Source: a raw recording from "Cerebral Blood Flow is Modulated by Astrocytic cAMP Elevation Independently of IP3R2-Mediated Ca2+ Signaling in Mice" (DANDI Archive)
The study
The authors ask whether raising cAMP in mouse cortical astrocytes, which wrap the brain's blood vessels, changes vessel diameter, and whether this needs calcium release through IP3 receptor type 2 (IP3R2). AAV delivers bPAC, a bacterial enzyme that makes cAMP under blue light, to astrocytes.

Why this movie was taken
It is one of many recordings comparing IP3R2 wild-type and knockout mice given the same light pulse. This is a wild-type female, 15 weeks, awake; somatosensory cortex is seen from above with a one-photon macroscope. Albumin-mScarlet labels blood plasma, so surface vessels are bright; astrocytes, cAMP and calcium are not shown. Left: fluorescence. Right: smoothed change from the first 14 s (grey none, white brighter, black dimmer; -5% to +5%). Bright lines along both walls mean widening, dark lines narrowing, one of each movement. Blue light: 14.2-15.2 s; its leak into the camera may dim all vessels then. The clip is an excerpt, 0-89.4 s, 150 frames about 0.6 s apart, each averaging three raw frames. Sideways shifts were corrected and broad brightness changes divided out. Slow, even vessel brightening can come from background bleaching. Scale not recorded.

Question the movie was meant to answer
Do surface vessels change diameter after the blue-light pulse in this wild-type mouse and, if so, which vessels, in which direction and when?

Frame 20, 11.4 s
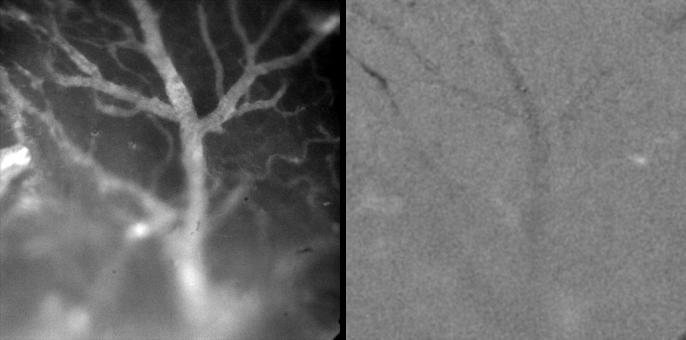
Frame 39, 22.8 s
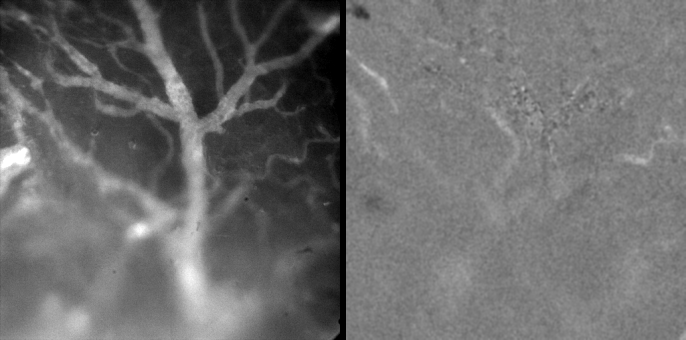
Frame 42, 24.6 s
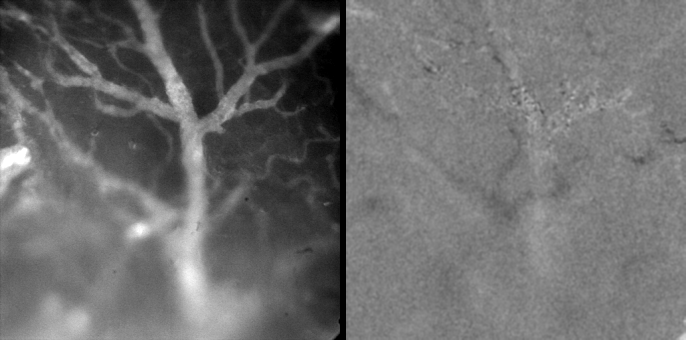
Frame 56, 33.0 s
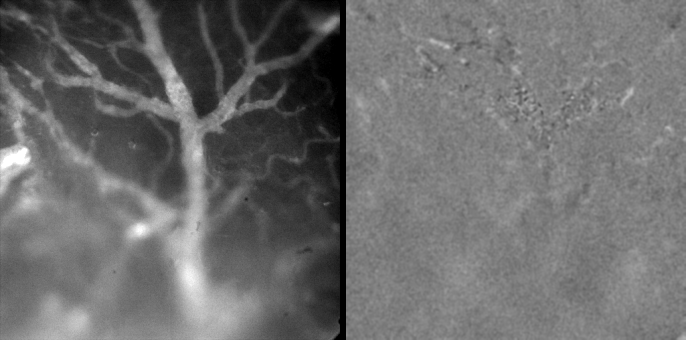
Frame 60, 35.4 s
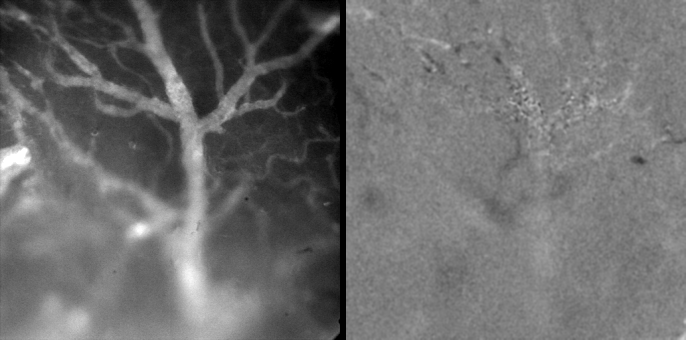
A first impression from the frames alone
A single thin vessel brightens in steps, lengthens at both ends and holds its gain. Frames: the line is faint at 12.6 s, before the light. It is clear from about 33 s, brighter by 68.4-69.0 s, has a curved extension at its far end from about 70.8 s, and gains a segment toward the trunk by 89.4 s. The curved and winding vessels return to baseline after each swing; this line does not. Its growth from a short segment outward resembles a dilation spreading along one vessel. Inference: it may be a slowly dilating small arteriole, a vessel recruited to plasma-rich flow, or albumin collecting along its wall. The pre-light onset argues against assigning it simply to cAMP. Drift is visible in neighbouring speckle and could contribute, but a one-signed line that keeps gaining is not the paired bright-dark edge expected from sideways drift.

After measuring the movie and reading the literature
Tiny vessel brightens without measurably widening
In one recording of an awake mouse, one tiny vessel doubled in brightness over 90 seconds without clearly widening while a dark gap crept along the vessel beside it, as if blood there had nearly stopped and plasma was replacing red cells; the rise began before the light pulse.

The claim rests on one vessel and one neighbouring segment, in 1 of 6 movies. Its cause is untested: there is no blood-cell label, flow measurement, light-free trial or second recording of this vessel.

What is seen is firm. The brightest stretch of a thin vessel doubles its contrast in 90 s while fitted width stays near 1.4-1.5 px; a thinner part of the same line fits at 1.1 px, so the lumen is resolved and dilation alone should have widened it. Most thin vessels elsewhere do not change, image shifts are at most 0.06 px and sharpness is stable. The rise precedes the blue pulse and is fastest before it, so light did not start it. Several segments step up together at 65-67 s.

The first reader saw one vessel lengthening at both ends. At the trunk end the bright front advances, but 98% of the core's slow change is one fixed pattern growing, so it may simply brighten in place. The far extension is partly a neighbouring segment, where the informative event occurs: a dark gap travels about 11 px in 70 s, dimming fixed points in order before they brighten. A simulated static gap between brightening flanks does not move.

With fluorescent plasma, blood cells look dark (established knowledge). The best reading is very slow flow with plasma replacing cells (inference, about 55%). Evidence against or weakening it: no motion is proven inside the core itself; speckle over the trunk grows; a faint parallel vessel also brightens, possibly through blur; and the ramp and two-component screens flag branches in other movies too, which were not all inspected. Albumin on the wall and small axial changes remain rivals at about 12% each.

Processing: averaging three frames and dividing out broad brightness cannot make a 4 px line double or a gap travel (inference), though averaging to 0.6 s hides individual cells and the excerpt hides the true beginning and end. The right panel's baseline subtraction exaggerates small changes, so measurements used the left panel.

Elsewhere, 0 of 5 movies shows the doubling at constant width; a knockout has a similar-sized but irregular gain. The nearest opened paper, PMC10495839, shows stationary cell shadows in brief stalls, mostly under 8 s. What is left as new is slow plasma gain with a creeping gap, a variant rather than a new kind. The source paper could not be reached. Full-rate or line-scan imaging with labelled cells, and trials without light, would decide.

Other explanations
1. Slow dilation (about 10%): with blur at or below 1.1 px, a 1.4-fold wider lumen should raise the core's sigma to about 1.7 px; observed 1.43-1.46 (calculation). One half rises about 7%, within fit error, so slight dilation is possible; it does not explain the travelling gap. 2. Albumin on or beside the wall (about 12%): fits the core's separable, held gain; does not predict the neighbour's travelling gap or the 48-59 s sag. 3. Small axial movement or change in overlying tissue (about 12%): for it, speckle SD over the trunk grows from 4 to 18 and the faint parallel vessel brightens; against it, shifts, sharpness and most thin vessels are stable. 4. Plasma fraction rising in flowing, not stalled, blood (about 7%): fits the core, not the slow gap next door. 5. Bleaching or flat-field division (about 2%): acts broadly. 6. Light or cAMP as initiator (about 2%): the rise precedes light; later modulation is untestable here.

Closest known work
Nearest, opened in passages: PMC10495839, Bessel two-photon detection of capillary stalls. Same: dark shadows, mostly red cells, stay in place in labelled plasma and are read along length against time; most stalls last under 8 s. Left as new: a gain in plasma signal over more than a minute in one thin vessel, with a slowly creeping gap in its neighbour; not described in the passages read. PMC12340613 (opened in passages): spontaneous stalls in healthy mice lower oxygen; point readout, other vessel class. PMC8962364 (opened in passages): pericyte loss increases stalled segments by OCT; signal drops, not plasma gains. PMC10487464 (opened in passages): related method with Vittani as co-author, albumin-mScarlet through thinned skull with dural vessels observable; arteriole diameters. PMC11249390, PMC10581236: search openings only.

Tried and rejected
Sustained-ramp detector: not specific; the main vessel's component ratio of 1.32 is below others at 1.35-1.7 and one 2.86 on a near-zero baseline. Core-contrast search singled it out in its own movie (1.89), with 1.81 in 415KO, whose kymograph differs. Two-component kymograph screen: not specific; fractions in the two main paths are only 0.04 and 0.02. Static-gap simulation: fails to move the dip. Link to the oblique vessel: fast-residual correlation 0.08. Drift and defocus: not supported. First width estimates clipped the weak left part (1.5 to 2.5 px); Gaussian fits give constant 1.1 px. One script failed while printing after its plots, rerun as a check.

